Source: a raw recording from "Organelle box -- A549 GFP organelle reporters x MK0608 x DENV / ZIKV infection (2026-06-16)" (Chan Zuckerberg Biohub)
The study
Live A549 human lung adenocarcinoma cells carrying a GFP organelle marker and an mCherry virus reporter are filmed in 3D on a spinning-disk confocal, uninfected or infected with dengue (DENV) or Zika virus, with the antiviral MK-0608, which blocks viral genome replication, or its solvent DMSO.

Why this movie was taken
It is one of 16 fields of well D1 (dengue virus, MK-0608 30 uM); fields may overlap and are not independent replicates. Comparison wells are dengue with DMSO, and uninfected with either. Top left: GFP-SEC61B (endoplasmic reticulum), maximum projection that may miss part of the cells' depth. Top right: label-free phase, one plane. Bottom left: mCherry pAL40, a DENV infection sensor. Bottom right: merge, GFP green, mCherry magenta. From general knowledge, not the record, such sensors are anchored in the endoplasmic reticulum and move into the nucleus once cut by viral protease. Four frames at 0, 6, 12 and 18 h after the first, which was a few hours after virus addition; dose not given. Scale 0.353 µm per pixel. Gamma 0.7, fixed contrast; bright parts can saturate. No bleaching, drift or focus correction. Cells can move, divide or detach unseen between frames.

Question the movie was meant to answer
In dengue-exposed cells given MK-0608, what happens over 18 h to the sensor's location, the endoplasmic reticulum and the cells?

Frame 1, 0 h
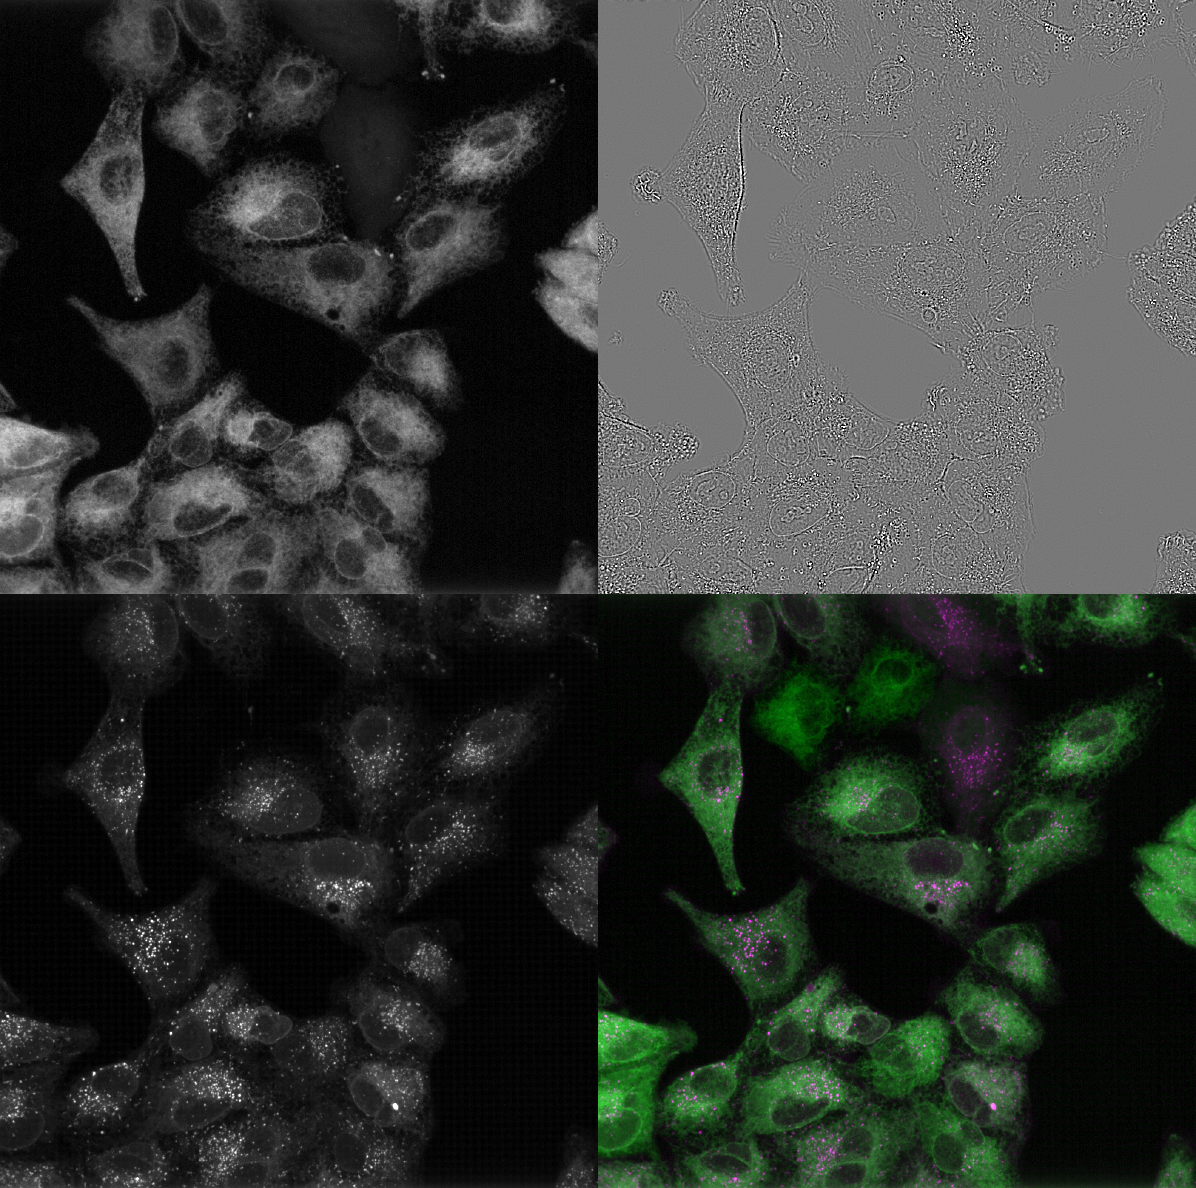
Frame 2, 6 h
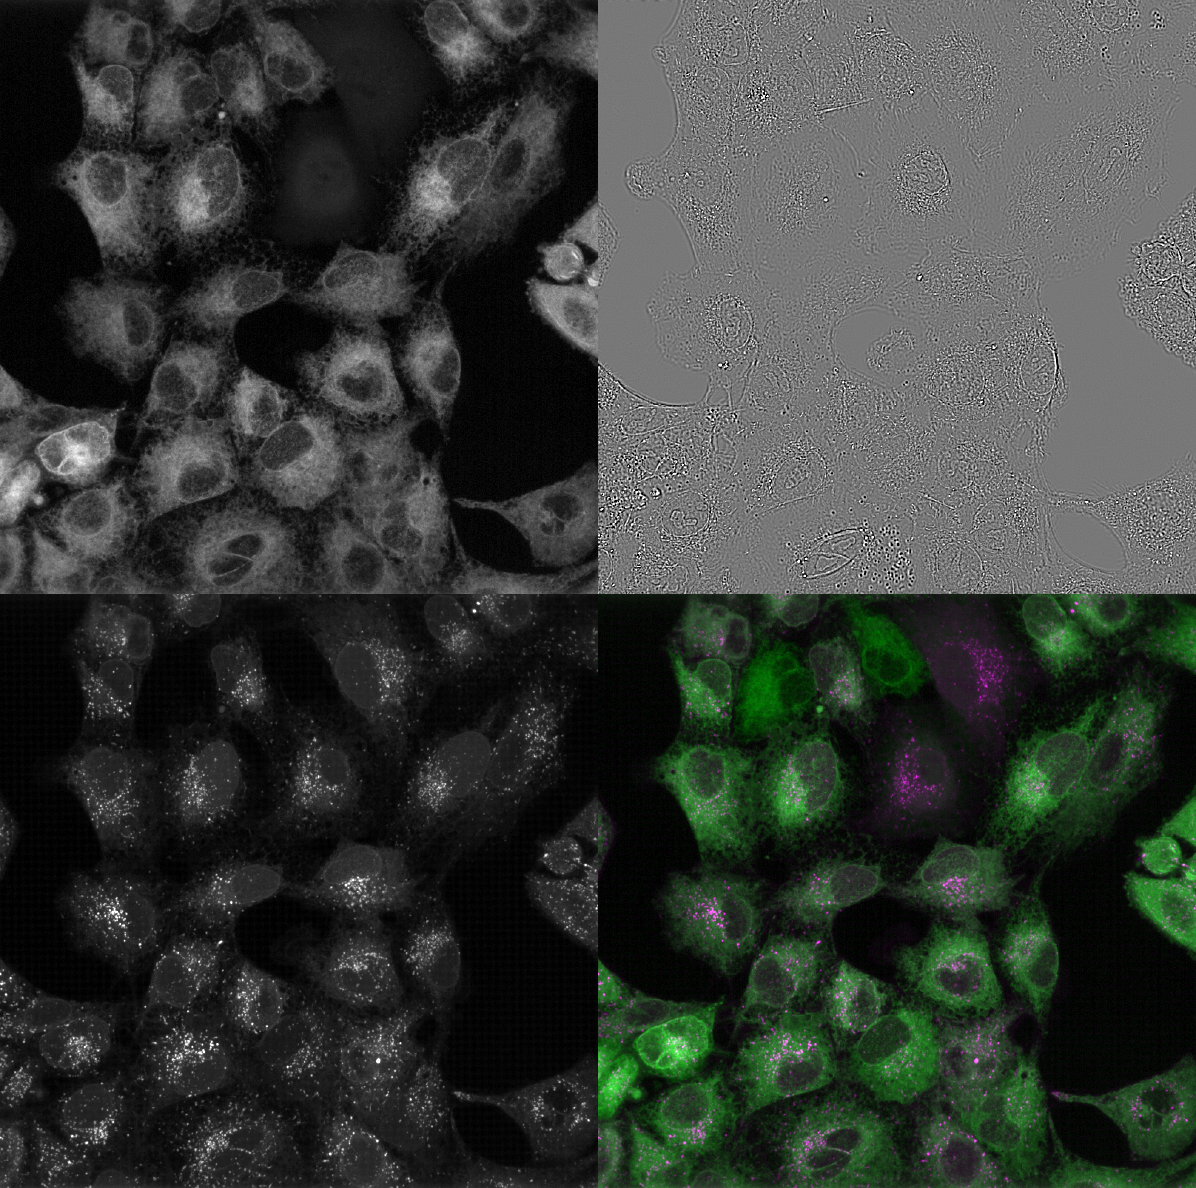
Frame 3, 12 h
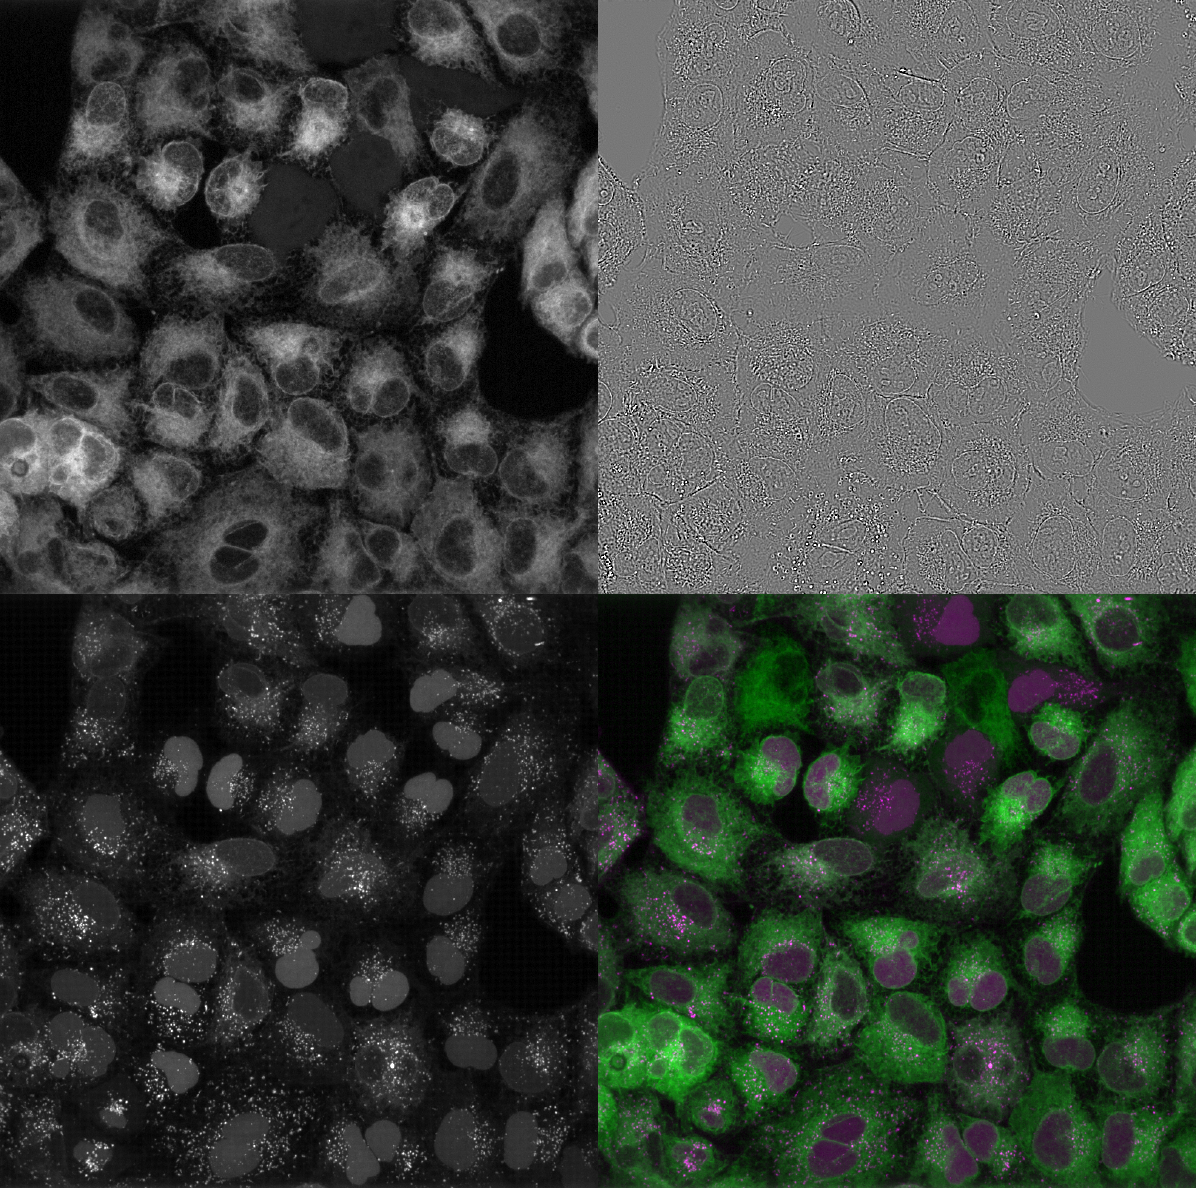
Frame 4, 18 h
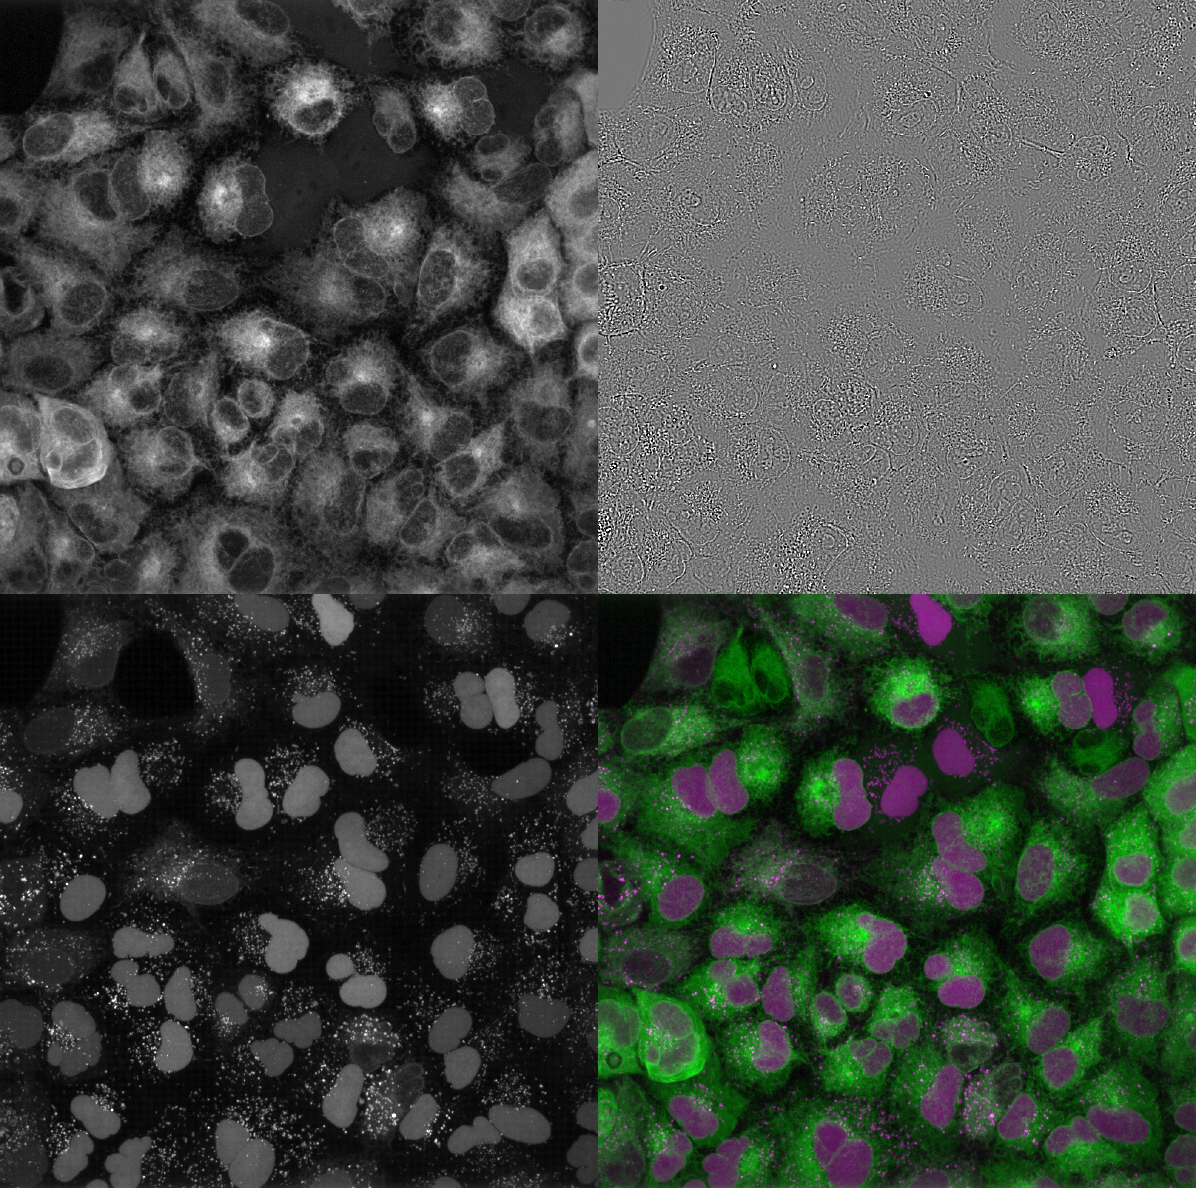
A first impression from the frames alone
Sensor is released late but almost field-wide despite 30 µM MK-0608. Seen: no nucleus is clearly filled at 6 h. About 31 of 44 scored nuclei are filled at 12 h, and about 48 of 55 strongly filled at 18 h. Known: the compound blocks the viral polymerase but not translation of incoming genomes. Inference: two routes could give this delayed, fairly synchronous escape. Replication may be slowed until protease crosses a threshold, or protease from many incoming genomes may build up with little replication. A third option is that active drug declines with time. The record separates none of these. Uninfected wells given drug show no comparable shift, which argues against a drug artefact.

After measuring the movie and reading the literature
Antiviral well: dengue sensor late, not stopped
In one well of dengue-exposed lung cells given 30 µM MK-0608, the dengue protease sensor still filled about 55 of 64 nuclei in this field (about 34 of 50 in a second field of that well) by 18 hours, later than in the one infected well without drug, most simply because the drug only partly slows the virus, which was not tested.

What cannot be tested comes first. Whether the drug caused the lag, and whether it did so by slowing genome replication, needs viral RNA, a dose series and replicate wells at matched virus dose. None exists here, and each arm is one well.

What is seen is firm. The sensor begins in perinuclear puncta, a faint reticular pool and a nuclear rim; once cut by viral protease (general knowledge) it fills the nucleus. In the drug-treated dengue field 0 of about 32 nuclei are clearly filled at 6 h, about 28–32 of 44 at 12 h and about 55 of 64 at 18 h, matching the reader's scores within my counting error. A second field of the well is slower: about 11–17 of 42 at 12 h and 34 of 50 at 18 h. Two dengue-DMSO fields already have about 12 of 38 and 7–10 of 45 at 6 h, and about 45 of 53 and 55 of 63 at 12 h. Two uninfected fields, one with drug, never fill: 0–3 objects per frame, mostly false positives.

The diffuse cytoplasmic pool, largely independent of nuclear scoring, gives the same order: flat when uninfected, mostly lost by 12 h with DMSO, lost mainly between 12 and 18 h with drug, under nine analysis choices. The lag is about one sampling interval, but anywhere from 3 to 11 h depending on threshold.

Some measurements cut against a clean story. At 6 h the nucleus/cytoplasm ratio separates drug-dengue from DMSO-dengue (pooled p=0.003), but absolute nuclear brightness does not (p=0.16), and the main field is brighter than uninfected drug cells (p=0.003). Weak early release under drug is therefore possible. Twelve-hour nuclei range from empty to full, so 'fairly synchronous' fails.

Projection, gamma or saturation could blur ratios but would not fill nuclei in infected wells alone; saturation is below 0.1%.

Partial inhibition is the simplest explanation. The compound's EC50 against dengue and related viruses is quoted as 5–15 µM, only 2–6 fold below the dose used; against this, 11 µM nearly abolished Zika antigen in Vero cells. A different effective virus dose between wells is the main rival. Protease from incoming genomes with little replication stays open, but nothing here favours it.

The nearest paper opened follows a similar dengue sensor in U2OS cells, with translocation from about 8 h; a Zika sensor behaves alike in A549. I found no open paper pairing such a sensor with MK-0608. What is left as new is small: a lag rather than a block, in one well, and a caution that a single late time point would hide the difference.

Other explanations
1. Well-to-well difference in virus dose, cell state or handling, with little drug effect. FOR: one well per arm, dose unrecorded; the two drug fields differ widely at 12 h (~28–32 of ~44 vs ~11–17 of ~42). AGAINST: both drug fields lag both DMSO fields at 12 h. About 16%; untestable here, and may add to the main cause.
2. Protease from incoming genomes with replication largely blocked. FOR: the sensor reads protease, not RNA; first-round translation does not need the polymerase (general knowledge). AGAINST, weakly: filled nuclei in D1_0 brighten from 12 to 18 h (167 to 204; DMSO 225 and 273 at 18 h), but cumulative cleavage of a finite sensor pool would also do that. About 12%.
3. Drug loss with time, late addition or slow activation in A549. Compatible with everything seen; not tested. About 9%.
4. Toxicity, leakage, focus, bleaching, saturation or projection artefact. AGAINST: uninfected+drug cells keep a flat diffuse pool and unfilled nuclei; saturation below 0.1%. About 3%.

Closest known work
NEAREST OPENED: PMC9640912. ER-anchored dengue protease sensor in live U2OS cells; nuclear translocation from ~8 h, half-maximum ~14 h after infection, none in mock. Same: sensor principle, virus, time scale. Differs: cell line, 20 min frames, no antiviral in the passages read (drug screening is suggested).
PMC5850402 (opened in part): Zika protease sensor in A549; translocation seen from 8–9.5 h, none in mock. Same: cell line, readout. Differs: virus; antiviral screening only proposed in passages read.
PMC4862633 (opened in part): same compound (7DMA) on Zika in Vero; virus-yield EC50 9.6 µM, CPE EC50 20 µM, 11 µM almost blocks antigen; cites 5–15 µM for dengue and others. Differs: virus, cells, endpoint assays.
PMC12057363 (opened): a fluorinated relative, not this drug. PMC5697845 (abstract only): dengue protease sensor using nuclear Cre. PMC7851548: attempted, not in the open collection.
LEFT AS NEW: only the pairing of a live dengue protease sensor with MK-0608 in A549, with a lag rather than a block, in one well.

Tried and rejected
A plain threshold on opened mCherry and a permissive detector were rejected as counts because both mark perinuclear puncta clusters in uninfected movies; a contrast cut separates infected from uninfected. Absolute nuclear intensity at 6 h was tried and did not separate the infected arms. A single lag figure (my earlier 5–8 h) was rejected: it moves with threshold. 'Fairly synchronous' is rejected: 12 h nuclei run from empty to full. 'Almost field-wide' is kept for D1_0 (~55 of ~64), not for the well (D1_15 ~34 of ~50). Per-cell onset was not attempted: frames are 6 h apart.

